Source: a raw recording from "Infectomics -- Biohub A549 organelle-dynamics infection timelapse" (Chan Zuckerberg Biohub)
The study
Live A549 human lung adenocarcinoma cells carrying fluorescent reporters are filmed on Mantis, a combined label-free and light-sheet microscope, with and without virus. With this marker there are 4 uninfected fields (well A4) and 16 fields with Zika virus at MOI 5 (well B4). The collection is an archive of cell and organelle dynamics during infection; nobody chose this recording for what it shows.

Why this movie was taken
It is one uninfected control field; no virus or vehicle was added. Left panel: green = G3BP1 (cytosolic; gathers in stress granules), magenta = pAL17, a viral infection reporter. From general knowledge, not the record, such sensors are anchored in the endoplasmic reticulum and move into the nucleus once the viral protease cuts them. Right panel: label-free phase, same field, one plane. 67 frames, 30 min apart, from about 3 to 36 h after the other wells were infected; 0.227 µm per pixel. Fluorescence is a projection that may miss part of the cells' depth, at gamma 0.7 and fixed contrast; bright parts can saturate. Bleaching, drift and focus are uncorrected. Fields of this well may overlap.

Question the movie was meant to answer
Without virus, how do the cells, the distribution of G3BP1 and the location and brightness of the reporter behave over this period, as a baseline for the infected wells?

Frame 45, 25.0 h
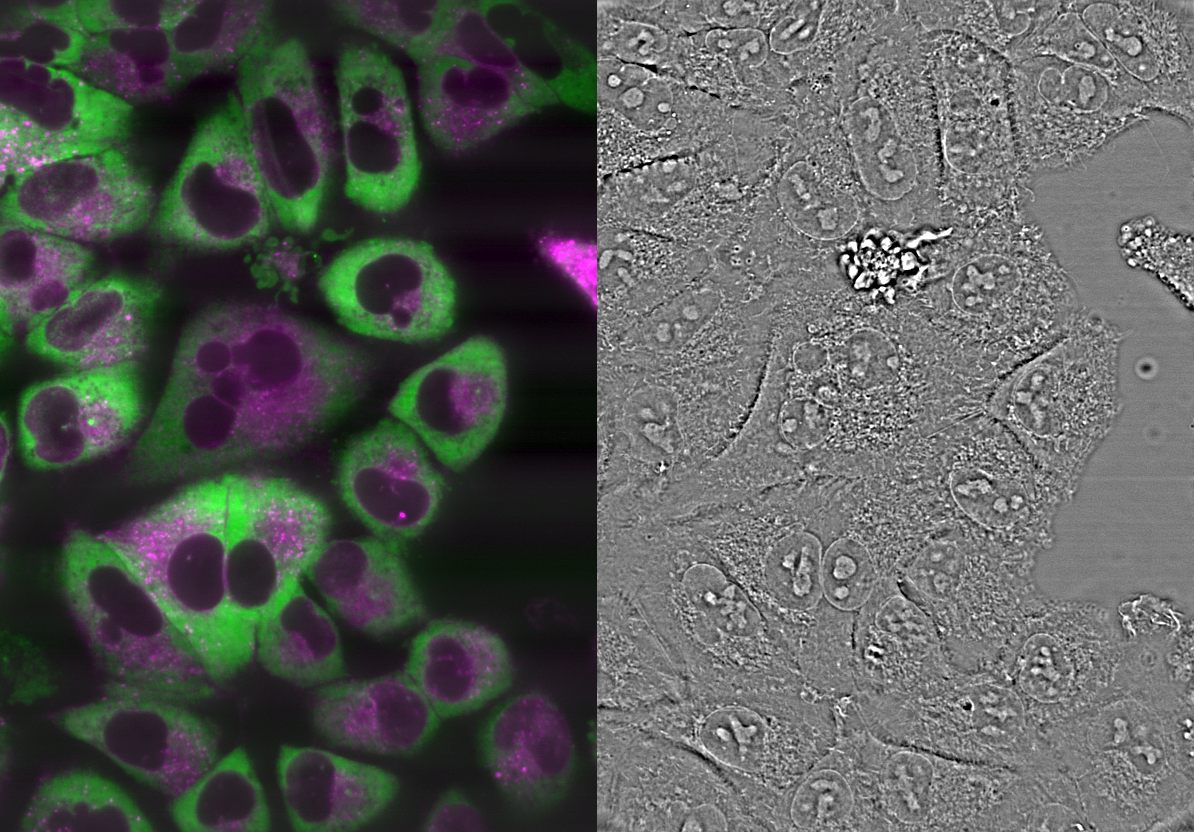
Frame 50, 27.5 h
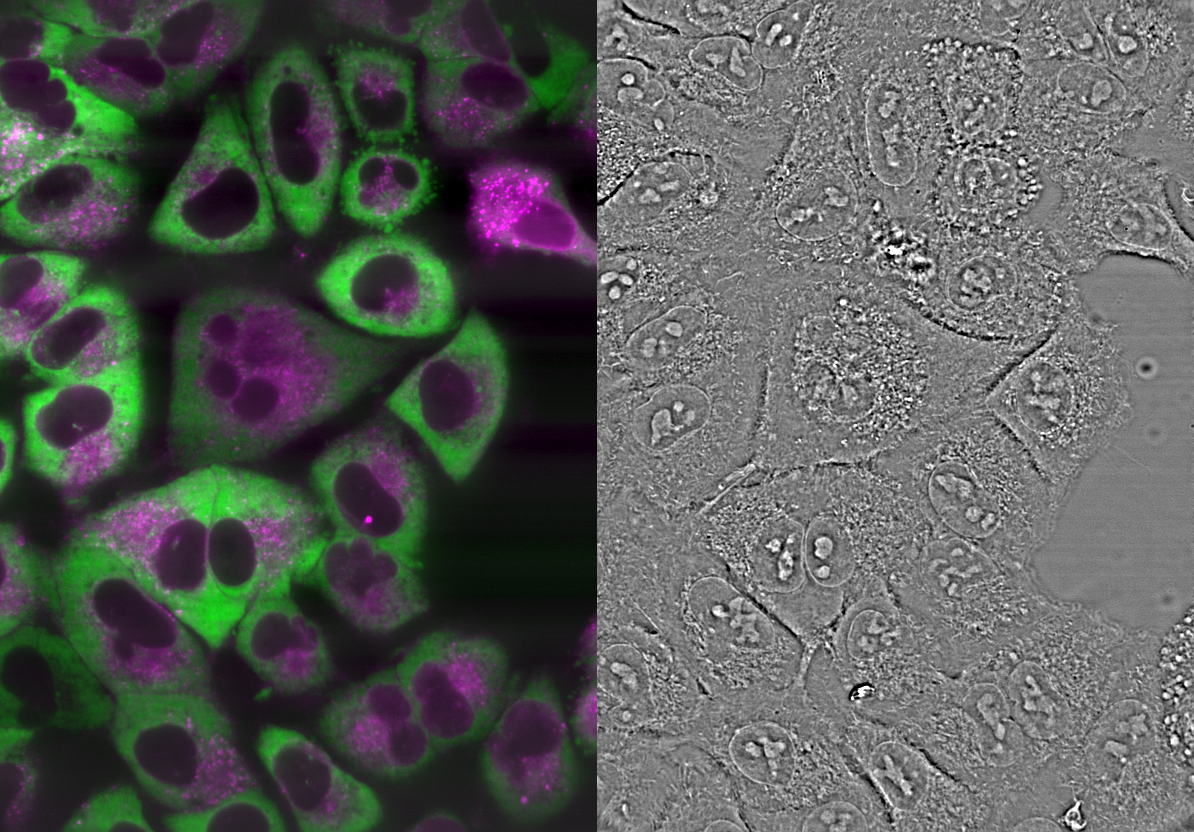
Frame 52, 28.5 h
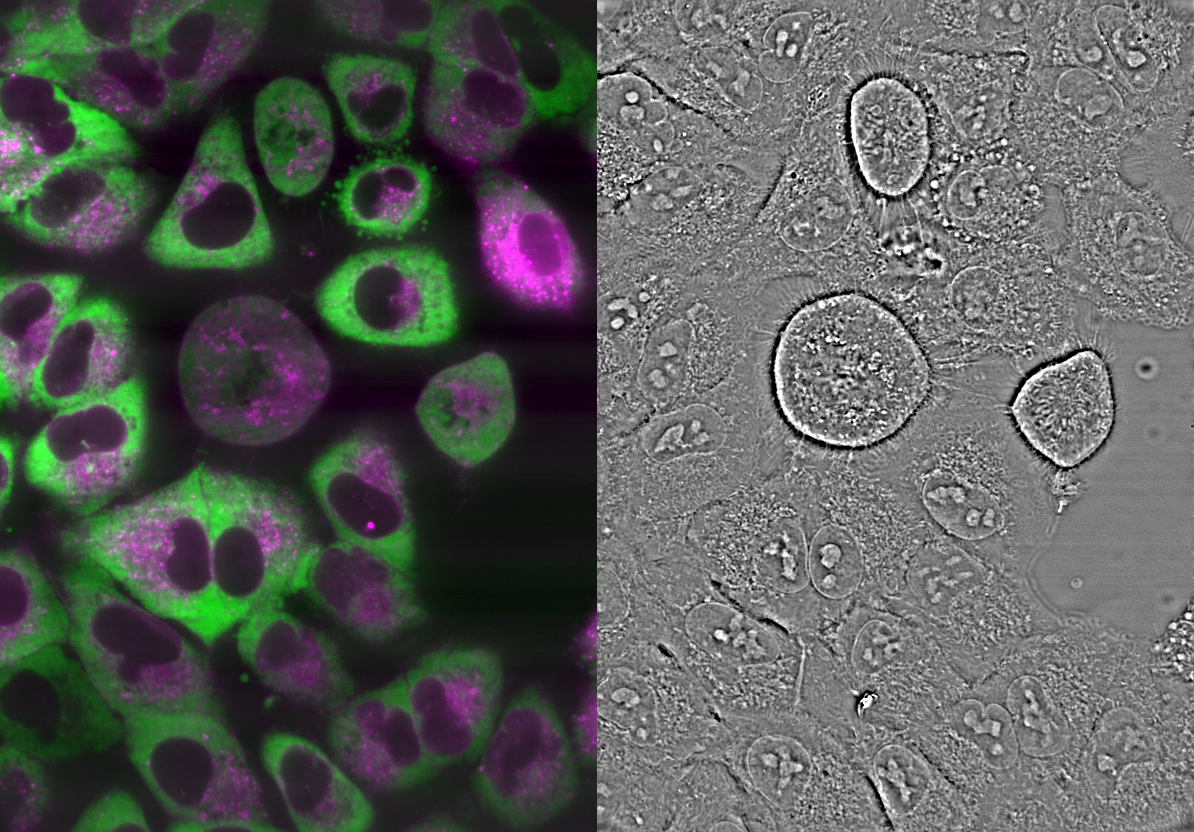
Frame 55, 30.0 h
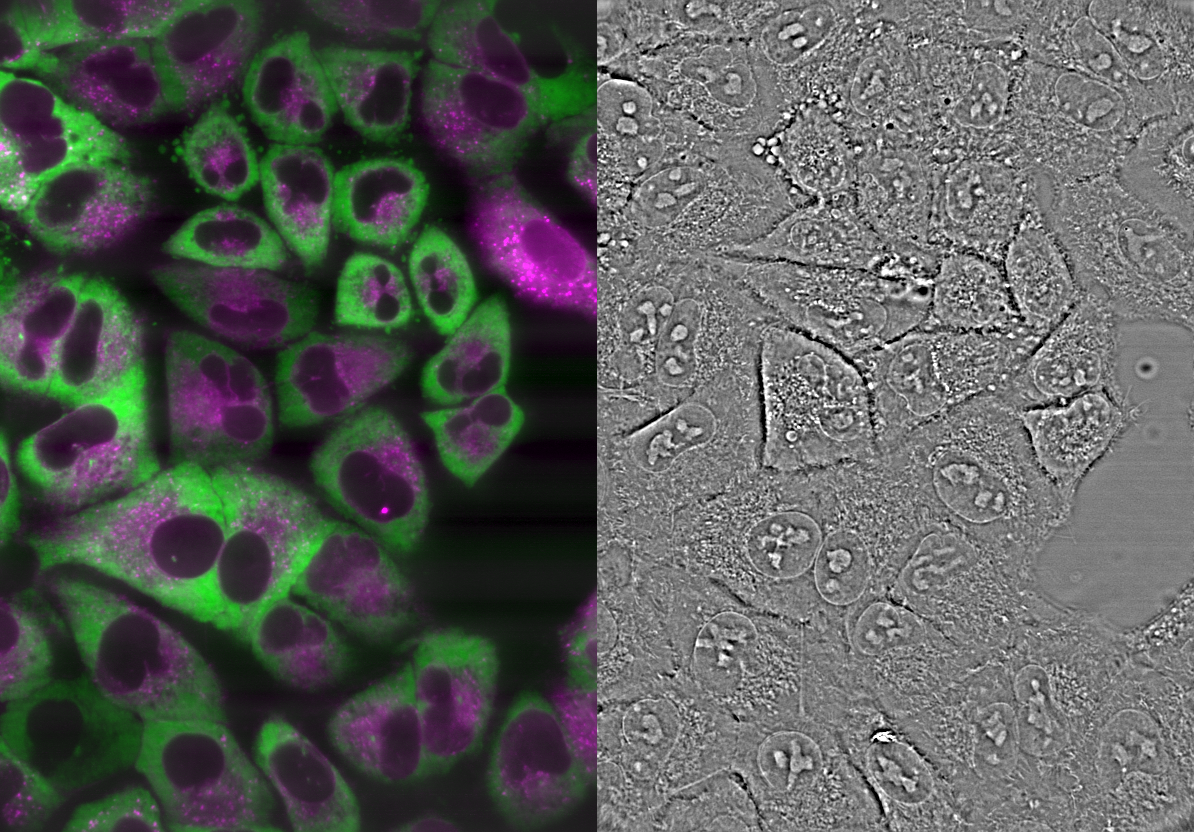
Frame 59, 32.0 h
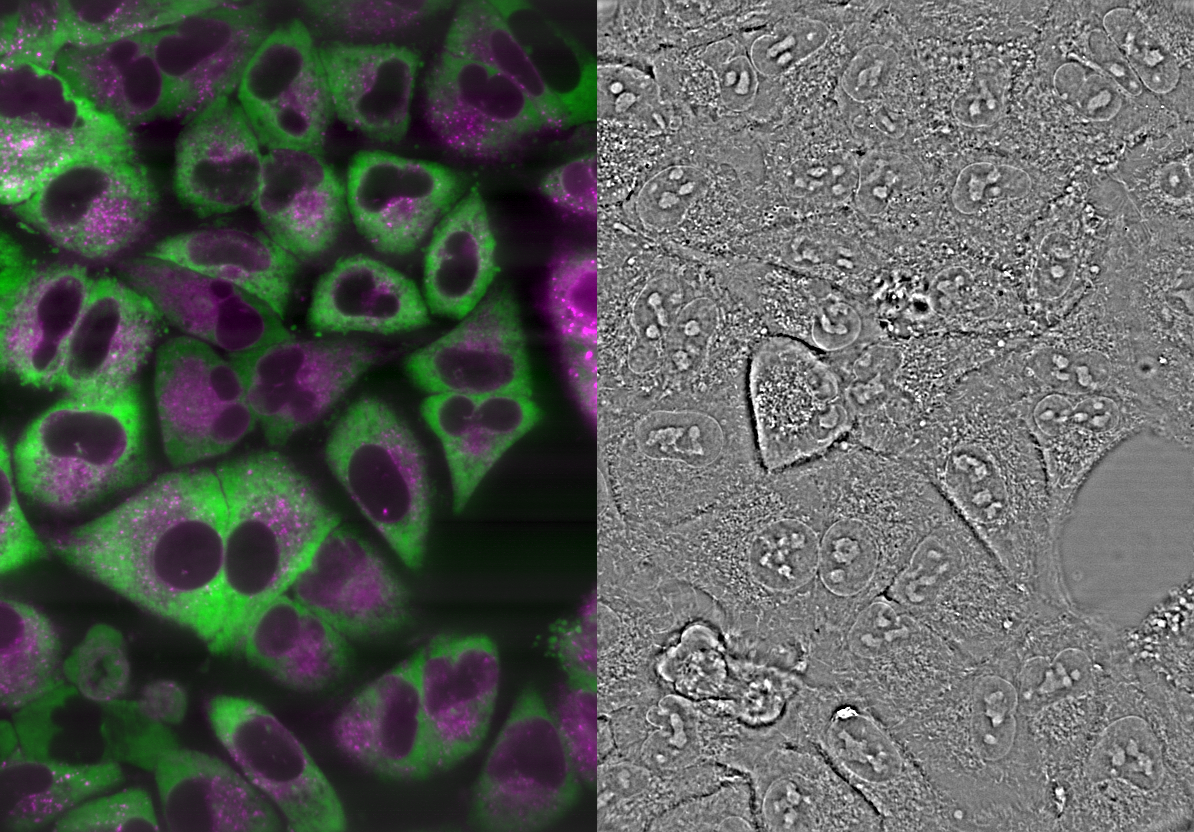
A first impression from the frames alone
A cell with several nuclei passes from intact nuclei to a three-way division in about 1.5 h, with no visible mitotic delay. Nuclei still exclude G3BP1 at 27.5 h. All visible outlines are lost together by 28.0 h, the cell is a sphere at 28.5 h, and by 29.0 h there are three bodies already containing G3BP1-free nuclear profiles. Neighbouring cells with ordinary nuclei take about as long. Multipolar spindles with many chromosomes often delay anaphase through the spindle checkpoint (established knowledge). The speed therefore suggests efficient kinetochore attachment on a multipolar spindle, or a weak checkpoint (inference). DNA and spindle are unlabelled, so the pole number is inferred from three bodies.

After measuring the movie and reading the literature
Many-nucleus cell divides at least three ways
One uninfected lung cancer cell with several nuclei went from intact nuclei to at least three daughter cells within 1.5 hours, within the range of its neighbours, but pictures every 30 minutes cannot rule out a short delay or show why it was not longer.

The mechanism first: whether this cell had efficient kinetochore attachment or a weak checkpoint is untested, because DNA and spindle are unlabelled, frames are 30 min apart and there is one such cell.

What is seen, in 1 of 1 multinucleated cell: nuclei exclude G3BP1 until 27.5 h, outlines are gone at 28.0 h, the cell is a sphere at 28.5 h, and three bodies with reforming nuclei are present at 29.0 h. Green minima in the nuclei stay low through frame 50 and rise afterwards. Outline loss to separation is thus 30 to 90 min.

Of 19 neighbouring divisions read by eye, 7 clearly show one outline-free frame, 6 clearly show two and 6 are ambiguous. This cell shows two, inside the range at its longer end. A delay of hours is excluded for this cell; one of up to about 50 min is not. 'No visible delay' is true only at this sampling.

The number of daughters is at least three. Phase shows a round, blebby object between them in frame 54, gone in frame 55. Sensor signal at its place exceeds that of another gap about threefold in frames 53 and 54, and the left daughter then gains 56% in area and one visible nucleus while its right sister gains 4%. This could be a fourth body merging back. Several measurements go against it: the left daughter grew as much (62%) in the interval before, G3BP1 at the spot has no excess in frame 53, and the sensor excess stays about twofold after the object has gone. I give it about 0.45; debris plus spreading is the rival. The projection may omit the top of rounded cells, so it could hide a fourth daughter or make a spreading daughter seem to gain material. It cannot create the three bodies, which phase confirms and which stay separate to the end.

None of three other uninfected fields shows a clear three-way division in downsampled sheets, and they offer no comparable cell for timing. Multi-part daughter nuclei also follow two-way divisions, so they are not specific.

The record reports none of this. The nearest paper opened, PMC2289843, timed multipolar divisions in HEK293: metaphase to anaphase averaged 91 min (16-220) against 34 min in bipolar ones, with tetrapolar figures sometimes giving three daughter nuclei. The intervals are defined differently, but 30-90 min conflicts with neither. Multipolar division of binucleated cells is also known. What is left is one more case, in an untreated A549 cell.

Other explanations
1. Short checkpoint delay hidden by sampling (about 0.45): two outline-free frames are at the longer end of the neighbours; not excluded.
2. No delay (about 0.45): equally compatible; mechanism untested.
3. Checkpoint slippage with lagging chromosomes: fits multi-part daughter nuclei and PMC2289843, but multi-part nuclei also follow two-way divisions here (other3 frames 29-34); not testable without DNA.
4. Three-way division with a passing dead cell or debris in frame 54 (about 0.55, versus 0.45 for a fourth body): for, debris nearby, no G3BP1 excess in frame 53, the left daughter's equal growth one interval earlier; against, nucleus-like outline in frame 53 and sensor signal in frames 53-54.
5. Earlier breakdown of the largest nucleus: below 0.1.
6. Projection: it may omit the top of a rounded cell, so it could hide a fourth daughter and could produce the left daughter's apparent gain in area, signal and nuclei as it spreads into depth. It could not produce the three separate bodies, which phase also shows and which persist 7 h. The 30-min sampling can produce an apparent absence of delay.
7. Splice or repeated frame: excluded.

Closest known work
Nearest: PMC2289843 (opened), Gisselsson 2008, H2B-GFP HEK293. Metaphase to anaphase mean 34 min (23-49) in 10 bipolar and 91 min (16-220) in 12 multipolar divisions; tripolar and tetrapolar figures, including a tetrapolar metaphase giving three daughter nuclei; anaphase despite an unsatisfied checkpoint. Same: multipolar division of variable duration. Differs: cell line, labelled DNA, finer sampling, and a different interval from the one measured here. Left as new: only one further case, in an untreated multinucleated A549 cell.
PMC3208627 (passages opened): binucleated cells enter mitosis and divide bipolarly or multipolarly; differs: cytochalasin-induced, other lines.
PMC6199859 (passages opened): A549 polynucleated giant cells; differs: staurosporine-induced, no multipolar timing.
PMC6721694 (not opened; abstract): heat-induced polyploid cells divide multipolarly in live imaging; differs: heat, other lines.
PMC13325660 (not opened; abstract): viable spontaneous multipolar mitosis; differs: sequencing-based study.
PMC2719800 (not opened; abstract): multipolar spindles common in early mitosis, multipolar anaphase rare; differs: colorectal cells.

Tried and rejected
Automatic void segmentation failed after frame 44, replaced by local minima. Watershed outlines failed in frames 50 and 54-57, replaced by hand polygons. Field-overlap correlation gave no convincing offset. Duplicate-frame check negative. My first draft gave a fourth body 0.6; lowered to 0.45 after setting the frame 53-54 growth and frame 55-56 gap values beside the supporting ones. Infected fields not opened, as they are not a control for this timing.

